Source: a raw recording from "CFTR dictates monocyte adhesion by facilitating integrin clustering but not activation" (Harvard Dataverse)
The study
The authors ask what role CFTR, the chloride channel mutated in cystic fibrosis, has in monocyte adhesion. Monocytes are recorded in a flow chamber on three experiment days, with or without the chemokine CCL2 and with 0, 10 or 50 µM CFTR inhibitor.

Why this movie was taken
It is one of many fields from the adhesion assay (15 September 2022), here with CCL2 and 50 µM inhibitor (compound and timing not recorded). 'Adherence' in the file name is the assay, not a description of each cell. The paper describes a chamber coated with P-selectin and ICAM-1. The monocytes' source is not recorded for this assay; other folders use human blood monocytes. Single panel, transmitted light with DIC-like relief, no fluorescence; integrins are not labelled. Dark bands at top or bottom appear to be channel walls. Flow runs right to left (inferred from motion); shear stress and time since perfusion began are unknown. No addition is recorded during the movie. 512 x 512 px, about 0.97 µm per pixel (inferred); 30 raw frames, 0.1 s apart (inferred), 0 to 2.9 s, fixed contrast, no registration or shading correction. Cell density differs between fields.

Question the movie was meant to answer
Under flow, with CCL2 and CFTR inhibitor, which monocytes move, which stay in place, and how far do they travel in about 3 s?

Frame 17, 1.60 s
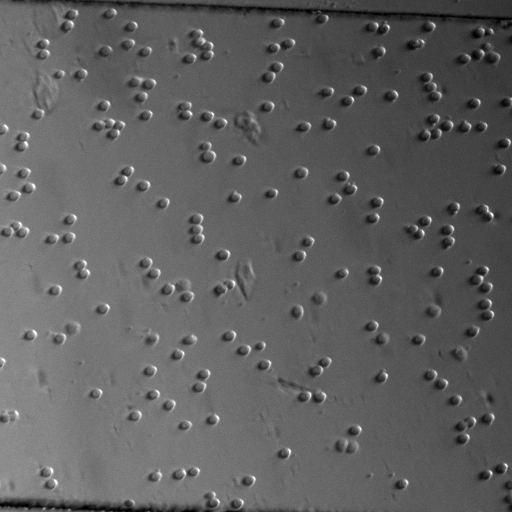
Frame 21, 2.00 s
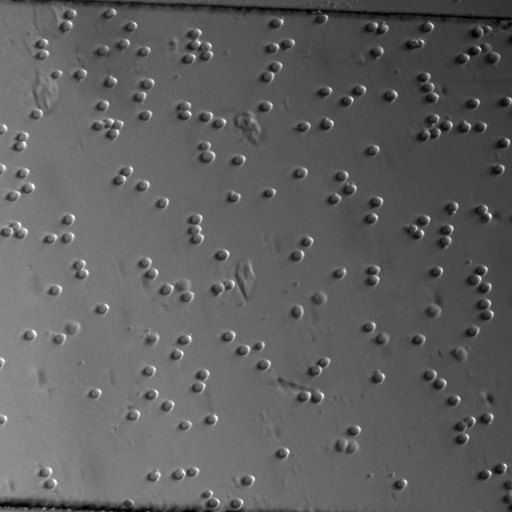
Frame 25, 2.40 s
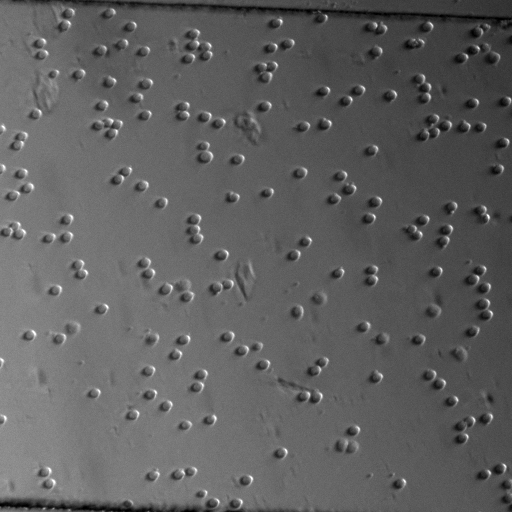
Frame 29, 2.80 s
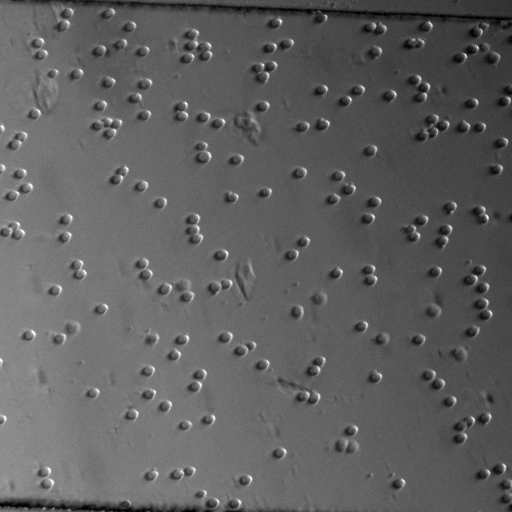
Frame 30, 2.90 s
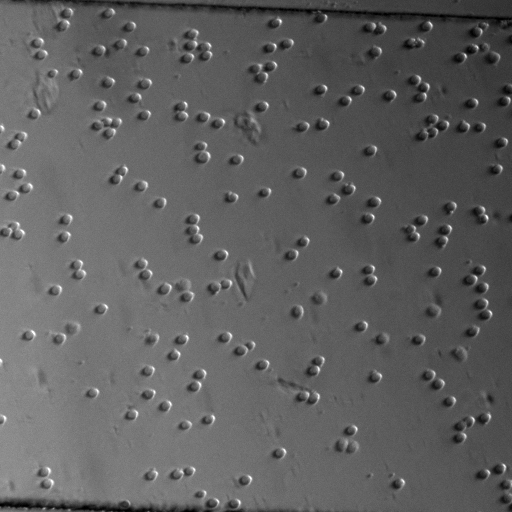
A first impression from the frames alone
A passing free cell seems to shake bound cells loose. Seen: as the free monocyte bends around the chain's uppermost cell, that cell shifts about 2 µm. The newcomer's arrival coincides with a shift of about 3 µm in the pair's upper cell. The chain's lowest cell slips almost 4 µm between 2.20 and 2.30 s, after the visitor has gone, while the middle cell only creeps. Inference: collision or the flow disturbance may break selectin bonds, perhaps with a delay. Slips would then depend on traffic of free cells as well as on each cell's adhesion.

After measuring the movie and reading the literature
One passing cell bumped neighbours; most do not
One free cell probably bumped bound monocytes as it passed, but in 755 other close passages only 48 bound cells slipped, about the number expected at random times, so an average passing cell does not shake bound cells loose.

The limits come first. There is no cell-free flow, the height of a streak above the wall is unknown, and bonds are invisible. The cause of the slips is therefore untested.

The event itself is seen. A free cell moving at about 1.2 mm/s enters in frame 21, bends over the top of a three-cell chain in frame 22, and a cell is then held beside a pair about 160 um downstream. The top cell steps 2.2 um and is kicked 1.3 um sideways, away from the visitor. The pair's upper cell steps 2.3 um on the arrival, and the chain's lowest cell steps 3.7 um two frames after the passage. Tracking scatter is 0.1-0.2 px and the shifts persist. A bump is the likely reading for the touched cells, about 65%. Against it, the top and middle cells already moved faster in frame 21, while the visible streak ended about 24 um upstream, and the lowest and pair cells had slipped earlier with no detected visitor.

The wider claim, that slips depend on passing traffic, was tested as the reader proposed. Streaks were detected and bound cells tracked in six movies. Leaving out the nominated event, 48 of 755 cell passages within 14 px were followed by a slip within 0-3 frames, 0.064 against 0.059 +/- 0.004 at shifted times; within 8 px it was 23 of 417, 0.055 against 0.061. A 5% injected effect raised these counts to 96 and 39. About 90% of passages come from one busy field, so this is mostly a result for that field. Outside it, 9 of 316 slips follow a detected passage.

Averages can hide rare contacts. In the busy field the short, sharp streaks, a rough sign of slow cells near the wall, were followed by slips in 4 of 32 passages against 0.034 expected (p = 0.042), one of about 18 comparisons. Arrivals against bound cells gave p = 0.041 with the nominated event, 0.11 without the main movie, and 0.64 without one clump as well. A contact effect stays open, at about 40%.

Stepwise motion on P-selectin is known: a tether break makes a rolling neutrophil jump (PMC4928115). Flow around a bound cell is known to change as another approaches and collides (PMC3281875). What is added here is a count, mostly negative. The source paper could not be opened. Single raw frames were used, so averaging or projection did not make the event, but motion blur hides the order of contact and movement within 0.1 s.

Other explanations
(a) Flow disturbance from passing cells without contact: no excess at 0-8 px; at 8-14 px in other2 0.075 vs 0.060 +/- 0.011 (1.4 SD). About 10%; frame-21 motion before contact is the one observation for it.
(b) Only near-wall contact or capture matters, about 40%. For: other2 short and sharp streaks, 4/32 slips vs 0.034 (p = 0.042), 2/19 within 8 px (p = 0.17); one of about 18 comparisons, length and sharpness being only proxies for height. Arrivals against bound cells: 25 pairs, 15 events, 1.28 vs 0.94 +/- 0.18 px, p = 0.041. Against: without the main movie 22 pairs, 13 events, p = 0.11; also without one clump, 20 pairs, 0.82 vs 0.91, p = 0.64. Slow streaks alone: 18/272 (0.066 vs 0.060).
(c) Delayed loosening of the lowest cell: in other2 no rise within 8 px; at 8-14 px 0.037 and 0.042 at lags 3-4, but 0.034 also before passage, so not specific. About 10%.
(d) Slip passed between touching cells: 0.035-0.055 at lags -1 to +2 versus 0.018 base, but 0/35 (main) and 0.024 vs 0.028 (other2) in a same-frame test. Unresolved.
(e) Streak overlap or tracking error: unlikely for the event (shifts persist); possible in other2 clumps.

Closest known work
PMC4928115 (passages opened), nearest for the slips: rolling mouse neutrophils on P-selectin make a microjump when a tether breaks (step 1.7 times the next, n = 22). Same: sudden steps on P-selectin. Differs: labelled tethers, 10 dyn/cm2, no passing cell involved. 
PMC8230032 (passages opened): review; tether rupture gives jumps of about 2 um, similar to the 1.5-1.7 um medians here, whose values depend on my 1.2 px cut-off. 
PMC3281875 (passages opened), nearest for the collision: flow around an adherent neutrophil as a tumour cell approaches, collides, aggregates, adheres and detaches; shear above the neutrophil 58.89, 60.91, 78.25 /s at approach, collision, transient aggregate. Same: a moving cell changes flow at a bound one. Differs: slips of the bound cell not counted in the passages read. 
PMC13685610 (passages opened): later work on actin cortex and clustering; no collision content in those passages. 
Left as new: only the count of slips against passages, mostly negative; not found in the searches made.

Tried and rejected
Rejected as causes: drift or pump pulse, repeated frames, streak overlap for the main event.
Measurements against my reading, all kept: main movie 4 of 7 cells within 8 px slipped (null 0.114, p = 0.042), falling to 1 of 4 (p = 0.25) without the nominated event. Other2 two-step displacement within 8 px 0.543 vs 0.489 +/- 0.033 px, p = 0.077, and for sharp streaks 0.521 vs 0.444 +/- 0.049, p = 0.077; main movie 14-25 px sharp streaks p = 0.038. Other2 sharp streaks 12/170, 0.071 vs 0.055 +/- 0.012, p = 0.125; short and sharp 4/32, p = 0.042. Busy field has more slips overall (2.4% of steps versus 1.3-1.6%), but is also more crowded and harder to track. 
First capture filter let in self-hops.
Raw frames are single-panel, unaveraged and unprojected, so projection cannot create the event. Background subtraction was used only for streaks, not cell positions. The 3-s excerpt holds few passages, and long blur hides contact order within 0.1 s.

